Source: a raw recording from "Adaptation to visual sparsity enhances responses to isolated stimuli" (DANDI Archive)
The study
The authors image genetically targeted neurons of the motion-vision pathways in living, head-fixed Drosophila by two-photon microscopy while the fly views light and dark patterns. They ask how these cells adapt to stimulus sparsity, that is, whether contrast changes are rare and isolated or dense. The optic lobe is built of repeating columns serving neighbouring points of the visual field, with ON (brightening) and OFF (darkening) pathways.

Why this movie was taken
It is one of many recordings across cell types, collected to compare responses to different stimulus statistics; this one shows Tm1, OFF-pathway medulla cells, in a female 2-7 days old (w+; R41G07AD, UAS-GC6f; R74G01DBD). GCaMP6f is brighter with more calcium. Top: fluorescence. Bottom: change from each pixel's clip median (grey none, white brighter, black dimmer). One plane; one minute starting 11.4 min into a 15 min recording; 4 raw frames averaged, about 0.31 s per frame at the stated 13 frames/s (the file also carries a conflicting 3). Smoothed, background subtracted; bleaching not corrected. Stimuli and their times are not recorded, nor is scale. Paired black and white edges may be tissue motion, speckle is photon noise and faint stripes are stray stimulus light. The clip was not chosen for its content and may be uneventful.

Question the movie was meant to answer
Does calcium in Tm1 neurons change during visual stimulation, and if so where, when and in which direction?

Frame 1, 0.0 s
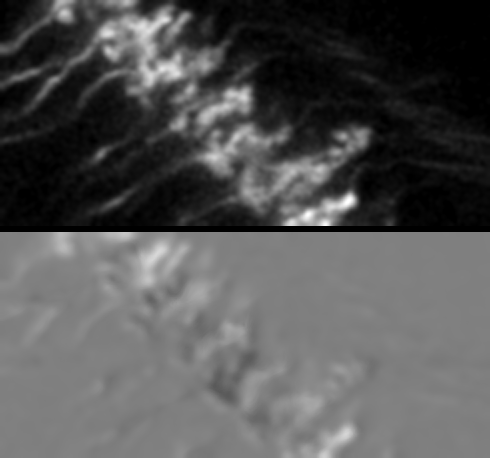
These are Tm1 neurons, roughly one per optic-lobe column, so neighbouring tufts along the diagonal band represent neighbouring points in the visual field. Each cell's arbors form bright, knotted clusters, joined to thin neurites with occasional swellings on one side, while fainter fibres run away on the other. The band is probably one medulla arbor layer, with axons on one side and cell-body fibres on the other, though a single plane cannot settle this.

From other work, Tm1 receives strong input from the lamina neuron L2, depolarizes when its point in space darkens, and releases acetylcholine onto T5, the first direction-selective OFF cells. Depolarization opens voltage-gated calcium channels, which GCaMP6f reports with a slower decay than the voltage. The experiment asks how this signal adapts when contrast changes are rare or dense.

At this moment calcium appears uneven across columns: parts of the tufts toward both ends of the band sit above their one-minute median, most strongly in the end bundles, while a patch of the middle sits below it. That would fit columns seeing different local contrast histories, but some bright and dark areas adjoin, so slight tissue displacement could contribute. One frame cannot separate a response from resting differences or bleaching.

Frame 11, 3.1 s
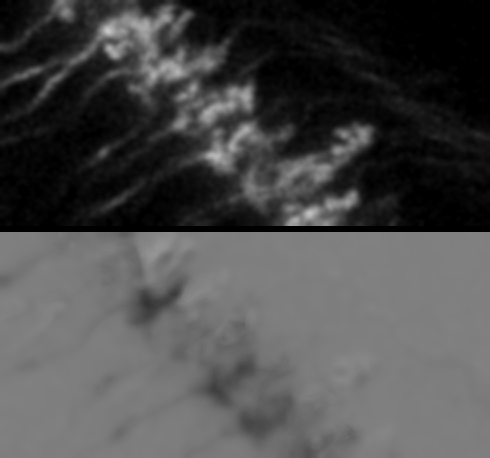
Calcium falls across much of the Tm1 array, mostly in the last second. Until about 2 s, separate tufts hold signals above their median and fluctuate modestly. The middle and lower tufts then drop to or below median by 2.5 s. The brightest tuft near the upper end stays high until then, but by 3.1 s has lost its excess, while the arbor just below it is among the most depressed. The middle and lower neurites have lost about a third of their usual signal, as much in proportion as the arbors; the upper neurites have lost only about a sixth.

The decline is too fast and too staggered for bleaching. It is largely one-signed, unlike the paired edges of sideways motion, though a small shift in depth could contribute.

Most likely, calcium channels are closing as OFF drive lapses and the cells repolarize. Brightening could also hyperpolarize them and lower tonic calcium, but in other work Tm1 calcium did not respond to bright bars (PMC8371135). GCaMP6f and calcium clearance would stretch the fall over hundreds of milliseconds. The stagger could reflect a pattern reaching columns at different times, but no stimulus record is available to test this.

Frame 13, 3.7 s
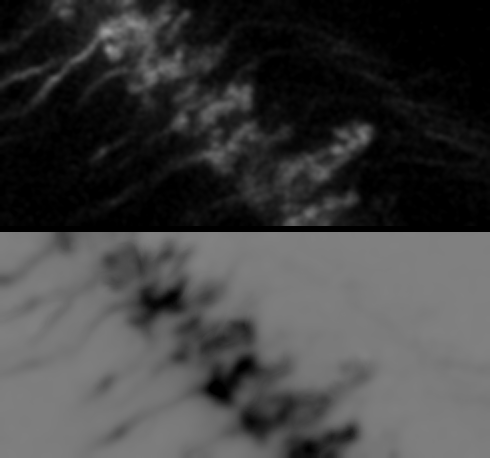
Calcium is now falling in nearly all the Tm1 columns in view, so what began as a staggered decline has become shared. By 3.4 s most tufts are below their median and by 3.7 s they are lower still, including the upper tuft that was last to lose its excess. In proportion, most arbors are down to 30–45% of their median, whereas the tuft at the upper end, its neurites and the outer tip of a lower arbor still hold about 60%. The lower neurites have lost the most, falling to 20–30%, so the drop is not confined to the arbors.

The knots keep their shape and position and some neurites stay bright, which argues against tissue movement as the main cause.

A shared fall would fit the end of a dense pattern: L2 drive to Tm1 lapses, calcium channels close and pumps clear calcium back toward a quieter level. The median may itself be raised by activity and is not a true rest level. Wide brightening, which hyperpolarizes L2, could look similar, but the lack of a Tm1 calcium response to bright bars in other work (PMC8371135) makes it less likely on its own.

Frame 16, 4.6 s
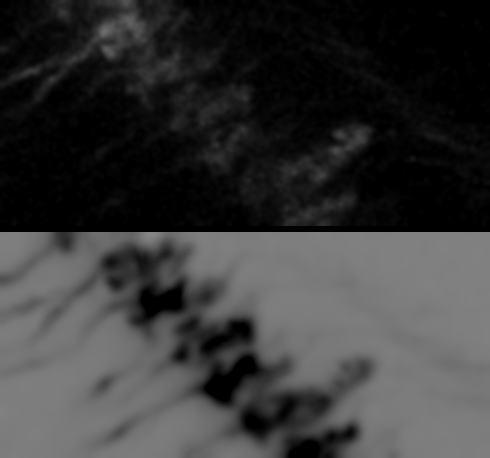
Tm1 calcium keeps draining from the whole array, and no column recovers. The array loses roughly a fifth to a quarter of its remaining signal every 0.3 s, so the dimming looks slower by 4.6 s. The middle and lower columns fade to about 10–20% of their median, their knots barely standing out, and their neurites and swellings nearly vanish. The tuft at the upper end with its neurites and the outer tip of the lower arbor keep nearly 40%. Higher GCaMP6f expression would scale trough and median alike, so it cannot explain that difference by itself; residual calcium or input, or light from outside the plane, might.

The fall has now lasted about two seconds, longer than GCaMP6f decay after one brief response would usually require. Calcium entry has therefore probably stayed low while pumps and exchangers lower the cytosolic level, as expected if a dense pattern has ended or the cells remain hyperpolarized.

Because the median is so much higher, these columns spend at least half the minute brighter than this. The structures keep their outlines and slip only slightly sideways, so movement explains little of the loss.

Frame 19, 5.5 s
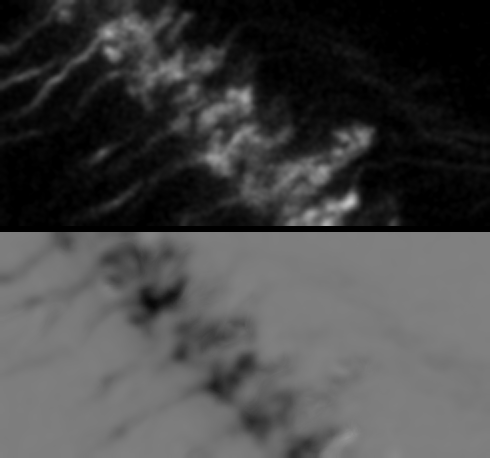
Calcium re-enters the Tm1 cells, and the columns recover in turn rather than together. A weak rise at 4.9 s appears in the upper tufts and lower arbors, while the middle columns barely change. At 5.2 s the tuft at the upper end with its neurites and the lowest arbor brighten sharply, while the middle columns stay near their floor. The middle tufts then jump by 5.5 s, their neurites and swellings refilling too, while the upper tuft has already begun to dim.

Most columns are still below median, so this is recovery more than a peak. Each main rise takes one or two frames, against a two-second fall, as expected if depolarization opens calcium channels quickly while clearance is slow. Darkening that reaches neighbouring points at different times is the likeliest cause, though the stimulus is unknown.

The whole field sits slightly to one side at 4.9–5.2 s and is nearly back by 5.5 s, so small edges that pass their median then are insecure. The staggered recovery is secure, because it holds for whole tufts.

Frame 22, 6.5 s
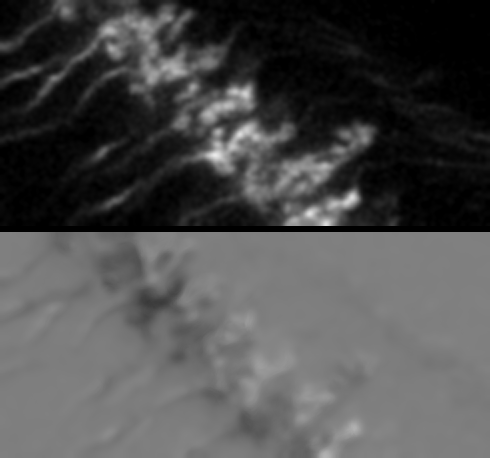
Calcium in the Tm1 array keeps recovering, but neighbouring columns now peak at different times instead of settling together at a plateau. Most tufts rise by 5.8 s, though many stay just below their median. By 6.2 s one part of the upper tuft, with its prongs, climbs well above median while the middle and lower columns slip back. By 6.5 s this reverses: the upper arbor loses its excess, while the middle columns and the outer tip of the lowest arbor rise past theirs. The base of the tuft just below the upper one stays depressed throughout, and several neurites and swellings partly refill.

Opposite changes with the knots in place argue against focus drift or stray light, and strengthen the case for column-specific input. Probably L2 and other inputs depolarize each Tm1 cell when its own point darkens, with brightening or clearance following. A pattern moving or flickering locally would fit; stimulus timing is unknown. Abutting cells with a sharp border between them can therefore differ in calcium.

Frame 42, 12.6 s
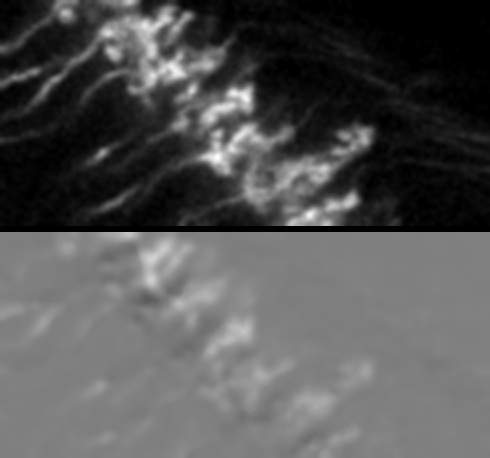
The Tm1 columns have left the shared trough and now gain and lose calcium repeatedly, with no fall as deep as at 4.6 s. Most arbors are raised at 8.6 s, many drop by 11.7 s, and at 12.6 s nearly the whole band is above median again, with several neurites and swellings refilled. Columns differ in timing: brief losses tend to reach the lower arbors first and the upper tufts about 0.3 s later, as when the lower arbors dip at 11.4 s and already refill as the upper tufts sink at 11.7 s. Repeated OFF drive that depolarizes each cell, with clearance in between, would explain the modulation, and the ordered delay suggests a pattern moving across neighbouring points. There is no single clear rhythm.

From 6.5 to 11.7 s many arbor bases stay below median beside brighter outer parts, and the contrast weakens at 12.6 s. The knots hold their places closely throughout, so this steady base-to-tip difference is probably an offset from a median that pools other tissue positions. It need be neither movement now nor separate calcium compartments.

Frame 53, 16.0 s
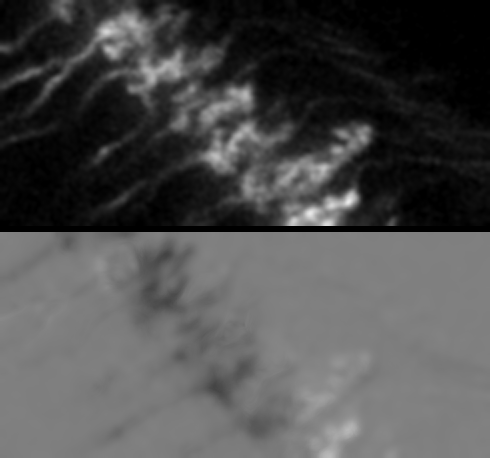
A brief loss of calcium passes along the Tm1 array from the lower columns to the upper ones. The tuft just below the fork dips by 14.2 s and recovers by 15.4 s, when most of the band is mildly above median. At 15.7 s the lowest arbor drops by about a third and its neighbour by about a fifth, while that upper tuft holds. By 16.0 s both lower arbors have largely refilled, and the upper tuft, the middle columns and their neurites have fallen instead, the arbors by about a quarter.

Probably OFF drive lapsed for a moment at each point in turn, so channels closed and reopened column after column. The same order appeared at 11.4–11.7 s, which fits a pattern crossing neighbouring points of the visual field, although its speed and form are unknown.

The fork's longer decline is less secure. It deepens after about 14.5 s as knots in the upper tufts begin to change and thin fibres on the presumed cell-body side come into view, so tissue leaving the plane probably adds to it. Such a shift would not readily make the lower arbors refill just as the upper ones dim.

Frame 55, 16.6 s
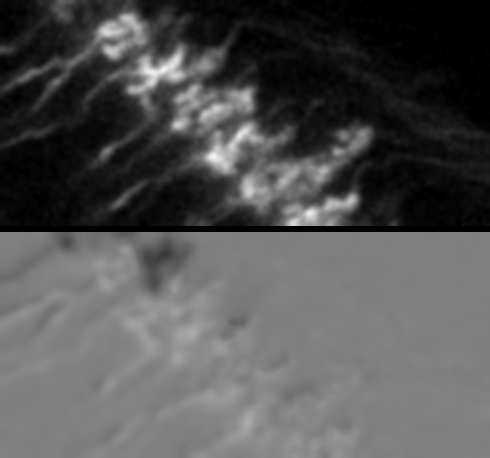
Most of the Tm1 columns regain calcium within about 0.6 s, in the order in which they lost it. The lowest arbors have already refilled and hold their excess at 16.3 s; the middle tufts are back to about median by then, and the tuft just below the fork follows by 16.6 s. The lowest arbors have by then lost most of their excess. Renewed OFF drive probably reopened calcium channels in one column after another, while clearance took over in the cells that had responded first.

Only the upper fork stays low, and movement clouds that reading. Knots in the upper and middle tufts sharpen and change shape, a thin fibre beside the second tuft comes into view, and upper neurites show paired light and dark edges. The fork is now almost invisible beside a bright neighbour, so it has probably left the plane, and its persistent loss should not be taken as low calcium in that cell.

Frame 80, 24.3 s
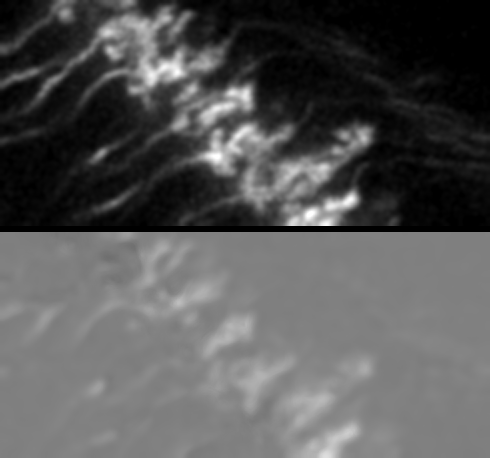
Tm1 calcium dips twice and then rises across nearly the whole array. At 17.8 s the middle and lower columns sit below median, and the upper tufts reach their lowest at 18.2 s, just as the lower ones refill. By 19.1 s the outer part of one middle tuft and the outer lower arbor are raised, while the tuft below the fork stays low. Most columns are raised from 20.6 to about 22 s, dip again at 22.5 s in the middle and lower columns and at 22.8 s in the upper ones, then recover sharply. From 23.1 s most middle and lower tufts are clearly above median, and at 24.3 s the lowest arbor is strong, with several neurites and swellings also raised. Probably OFF drive lapsed and returned column by column, again from lower to upper, and then became frequent or widespread enough for calcium to build up between clearances.

The upper fork stays missing through 20.3 s, then reappears by 21.8 s as a neighbouring neurite and a thin cell-body-side fibre come back into view. This joint return points to tissue moving back into the plane. The same return may inflate some later rises.

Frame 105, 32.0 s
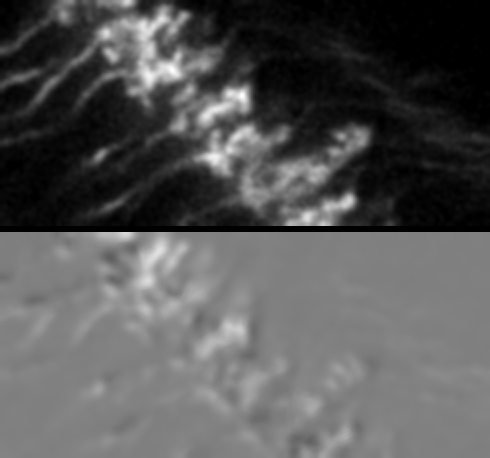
The Tm1 array holds a raised but modulated calcium level, with no return to the deep trough. The middle tuft stays at or above its median except for one brief dip at 29.8 s that most columns share; the lower and middle cells lose signal then, and the upper tuft's recovery is delayed to 30.5 s. The upper fork swings faster and wider, falling at 27.7, 28.6 and 30.2 s and rebounding each time within about 0.3–0.6 s, and is high again at 32.0 s. The lowest arbor also swings, with its largest excess at 29.2 s. Several neurites stay raised with their columns. Probably each column gets repeated OFF drive, and the middle cell clears too little calcium between depolarizations to fall below its median, whereas the fork's channels close long enough for visible drops. The intervals are irregular.

Position may explain part of the steady excess, since a median that includes moments out of plane would make a returned arbor look raised. At 32.0 s paired light and dark edges show that tissue has slipped slightly sideways, but the fork rises as a whole together with the tuft below it, so a calcium gain remains the better reading.

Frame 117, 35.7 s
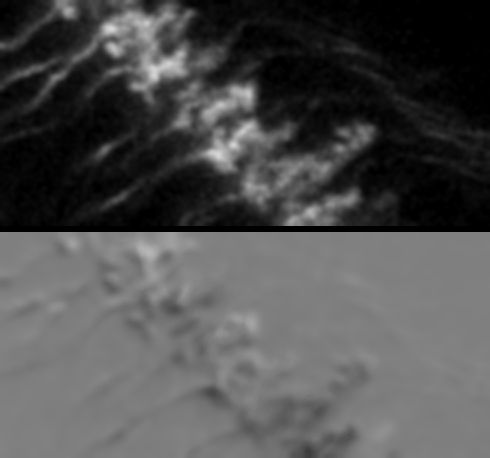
Tm1 calcium climbs across most of the array, then falls in two steps with a rebound between. The separate tufts strengthen from 32.6 s, and by 33.8 s the fork, middle tufts and lowest arbor are well above median. The first fall runs along the band: the lower arbors dip at 34.2 s while the fork is still near its peak, and the fork and middle tufts lose most of their excess at 34.5 s as the lowest arbor refills. From 34.8 to 35.1 s calcium rises again, more evenly, in arbors and their bases. By 35.7 s the lower and lowest arbors and several neurites drop well below median, while parts of the fork and of the tuft midway along the band keep some excess.

Probably OFF drive opened calcium channels in many columns, lapsed for a moment at one point after another, returned, then waned most in the lower cells. The lower-to-upper order repeats that of earlier dips, as expected if a pattern keeps crossing the columns in one direction.

Paired edges are strong at 33.2 s but largely gone at 33.8 s while the excess persists, so the rise is not just displacement. Knots and cell-body-side fibres change slightly at 35.1 s, so a small shift may contribute to the evenness of the rebound.

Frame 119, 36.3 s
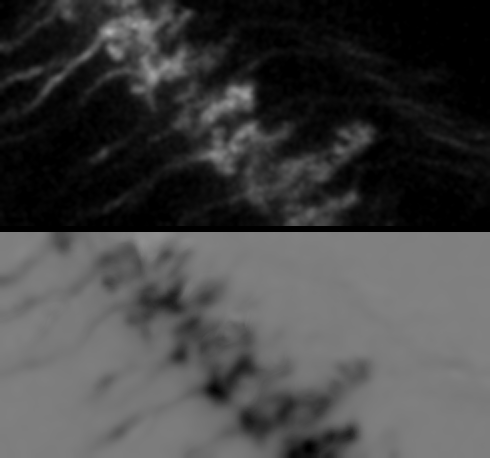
Calcium is now draining from nearly every Tm1 column, so the loss that was greatest in the lower cells at 35.7 s has become shared. At 36.0 s the lower arbors are down to 50–60% of median and the middle and second tufts to about 70%, while the fork is still near its median. By 36.3 s the lower arbors have sunk to about 40%, the middle ones to about half, and only a small patch of the upper tuft remains slightly raised. Neurites and swellings dim in step with the columns they serve.

This resembles the start of the first trough, when the lower cells also led the tuft at the upper end, by only 0.1–0.2 s. Most likely a dense pattern has ended and L2 drive has lapsed, so calcium channels close while pumps clear calcium; wide brightening is possible but less favoured. The repeated order could reflect stimulus geometry or cell differences; two examples cannot decide.

The knots largely keep their shapes and the change is one-signed, so a shift probably matters little. The bright outer edge of the mid-band tuft at 36.0 s coincides with a slight sideways slip, however, and is not secure calcium.

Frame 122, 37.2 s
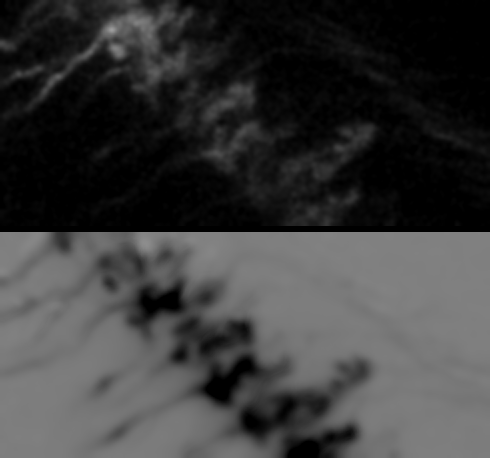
Tm1 cells keep losing calcium, and the array enters a second deep trough like the one at 4.6 s. The middle tufts dim at every step from 36.3 to 37.2 s, to 20–25% of their median, until their knots barely stand out. The lower arbors fall to about 17%, and the middle and lower neurites and swellings nearly vanish. The tuft at the upper end and its neurites again keep the most signal, just over half, although a knot at its base drops late, and the outer tip of the lower arbor keeps about a third.

No column rebounds, so channel opening is probably low throughout while pumps and exchangers clear calcium. That would fit the end of a dense pattern or sustained brightening. The return of the same broad fall, with the same upper and outer parts spared, favours a recurring stimulus plus stable local differences. Those are more likely residual calcium, residual input or out-of-plane light than GCaMP6f expression, which would scale the trough and the usual level alike. Two troughs cannot settle it.

Tufts hold their outlines as they fade, so depth shift probably contributes little.

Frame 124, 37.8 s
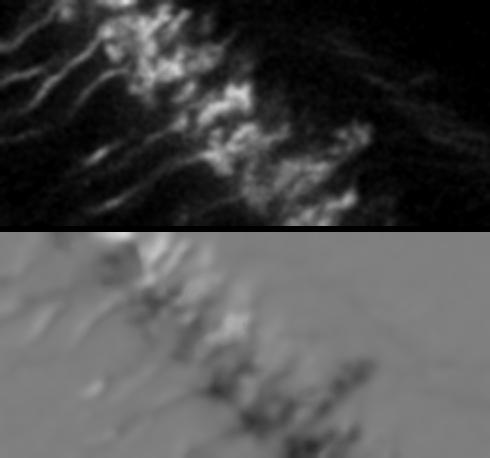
Calcium re-enters the Tm1 cells and ends the second trough, with the upper and middle columns leading the lower ones. At 37.5 s the upper and middle tufts begin to refill, along with several of their neurites and swellings, while the two lower arbors barely change. By 37.8 s the rise is array-wide and steeper. Outer parts of the upper tufts and of one middle tuft pass their median, whereas many bases and the lower arbors are still below it.

Probably OFF drive through L2 returned and reopened calcium channels, faster than clearance had emptied the cells. In the first recovery the lowest arbor rose early and the middle lagged. This different order suggests that stimulus timing at each point matters, rather than a fixed property of each cell.

Light outer parts beside dark bases, edges along neurites and a bright structure newly entering beside the upper tuft indicate a tissue shift by 37.8 s. The local excesses are therefore less secure than the shared refilling.

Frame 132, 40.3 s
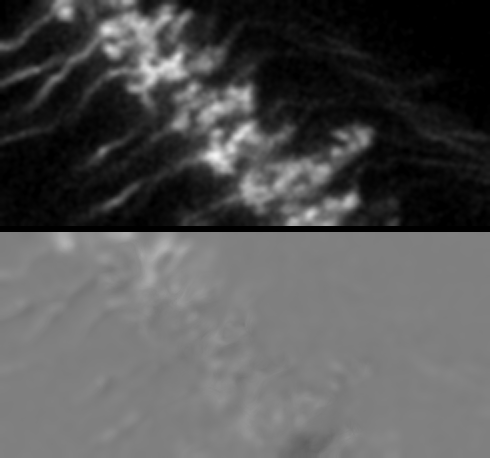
The Tm1 columns return to their usual calcium level in steps rather than one smooth refill, and the upper cells now lead the lower ones. The upper and middle tufts slip back at 38.2 s, especially at their bases, while the lowest arbor is still gaining; at 38.5 s the upper tufts recover as the lowest arbor dips. The upper and middle tufts then rise by 38.8 s and lose part of that gain by 39.1 s, when the lower arbors are still rising. At 39.4 s the lowest arbor is clearly depressed, though the outer tip of its neighbour is near median. By 40.3 s most arbors sit near or just above median, and only part of the lowest remains below.

Probably brief OFF inputs reopen calcium channels in one column after another, with clearance between them, so that the average level climbs back. Before the trough the delays of about 0.3 s ran the other way, from lower to upper. A pattern that has reversed its direction would explain this; a fixed delay in particular cells would not.

The middle tuft's outer excess lasts to 38.8 s, then fades as cell-body-side fibres reappear and light-dark pairing weakens. Displacement therefore probably produced part of it.

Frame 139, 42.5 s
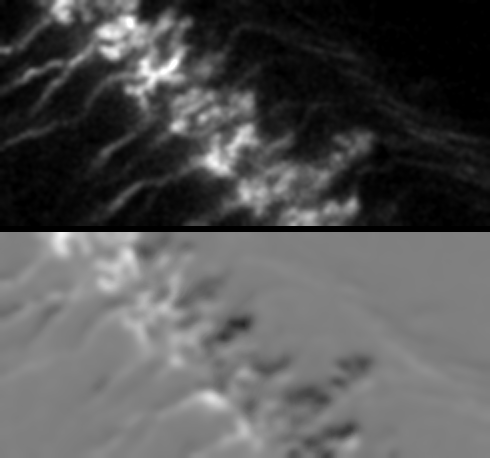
A brief calcium dip passes from the upper and middle Tm1 columns to the lower ones before tissue movement takes over the picture. At 40.6 s the upper and middle tufts and their neurites fall slightly below median together. By 40.9 s the upper tuft is raised again while the lowest arbors drop to 70–80% of median, and by 41.2 s the middle and lower columns are mostly back near their median. Probably OFF drive lapsed and returned at the upper cells' points first, in the same order as the steps since 38 s. These modest changes are the best calcium evidence here.

From 41.8 to 42.5 s nearly every column shows bright bases toward the axons and dark outer parts, a pattern that holds almost steady as cell-body-side fibres come into view. Separate calcium compartments in each arbor are possible, but a shift is likelier: it reverses the polarity at 37.8 s, also attributed to displacement. The modest extra brightening of the upper and second tufts at 42.5 s could be new calcium entry, but the lower cells' dark outer parts should not be read as a calcium fall.

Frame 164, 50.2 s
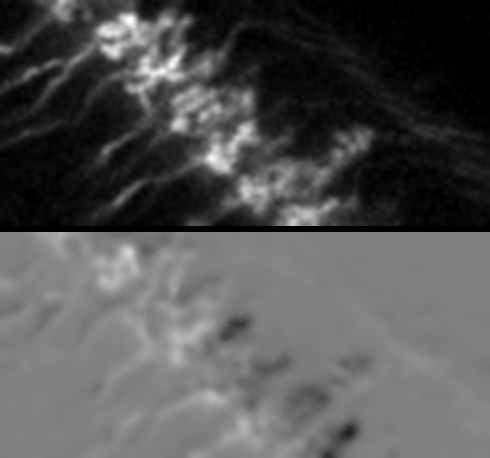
Tm1 calcium rises and falls again in most columns, while the tissue stays near the displaced position it reached at 42.5 s. Because the pattern of bright bases and dark outer parts persists in nearly the same places, changes over time are more informative than distance from the median. From 42.8 to 44.9 s the upper and middle tufts and several neurites brighten together. By 46.2 s most of that gain is lost. Two dips then pass down the band: the upper and middle columns fall at 46.2 and 47.1 s, and the lower arbors follow at 46.5 and 47.4 s. Most columns rebound at 48.0 s, weaken again by 48.9 s and partly recover at 50.2 s. Probably OFF drive opened calcium channels widely, lapsed at one point after another so that clearance dominated, then returned more weakly. The upper-to-lower order continues that of the previous seconds.

The arbor at the upper end loses most of its excess and stays near that lower level, whereas the tuft just below it remains raised throughout and the outer lower arbor moves back toward its median at 50.2 s. The lowest arbor's outer tip stays dark as its base brightens, which could still be displacement.

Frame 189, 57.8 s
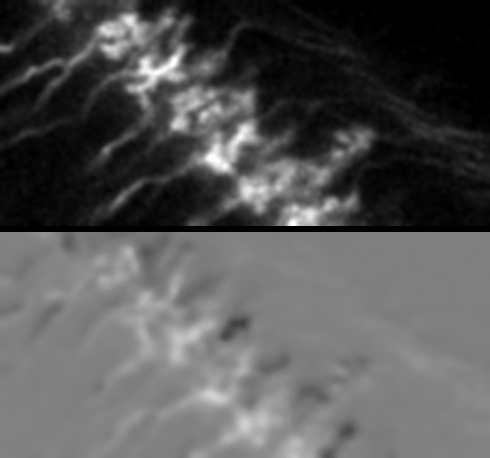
Tm1 calcium dips briefly, sits near its median in many columns, then rises across the middle and lower array and remains raised. At 50.8 s the middle and lower columns drop together to about 80% of median, recover partly by 51.1 s and change little to 52.6 s. A gain begins at 53.2 s, and by 55.4 s the middle tufts, the lower arbors' bases and several neurites are clearly brighter; much of this lasts to 57.8 s. The tuft just below the upper-end arbor, raised until then, loses part of its excess after 56.6 s. Probably renewed OFF drive opened calcium channels in many columns and recurred often enough to outpace clearance, while drive to that upper tuft weakened.

Around 53.5–54.2 s the dark outer patches weaken together as cell-body-side fibres change, then return by 55.4 s, so the tissue moved briefly toward its earlier plane and back. This supports displacement, not low calcium, as the main source of those patches. The rise is best judged between 52.6 and 55.4–57.8 s, when the tissue holds nearly the same position; the changes between are less secure.

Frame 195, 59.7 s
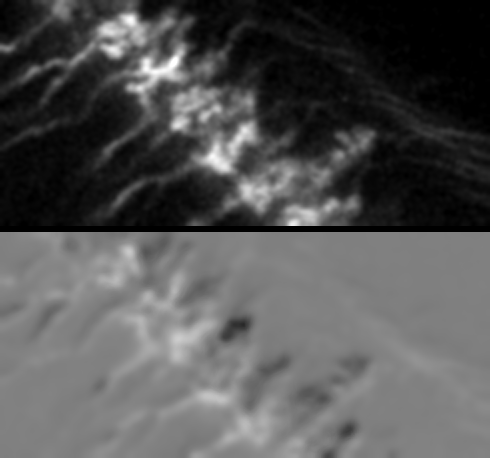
Tm1 calcium stays raised but dips and refills once, then begins to slip again, a small modulation compared with the two deep troughs. The upper tufts and their neurites weaken at 58.5 s, and by 58.8 s the lowest arbor and the middle tufts have lost part of their excess. Most regain much of it by 59.1–59.4 s, most clearly at the bright base midway along the band, then weaken at 59.7 s, mainly in the middle and lower columns. Probably OFF drive lapsed, briefly reopened calcium channels, and waned again.

At 58.8 and 59.7 s the dark outer patches deepen while the bases dim. Because both sides fall together, reduced calcium fits better than sideways motion, though the patches themselves still reflect displacement. The dark patches soften at 58.5 s, so slight movement may add to the upper tufts' weakening, but their lead over the lower arbors is the order seen repeatedly since the second trough.

Across the minute, Tm1 calcium changes in both directions, sometimes array-wide and sometimes one column after another; without stimulus times, linking this to contrast remains an inference.

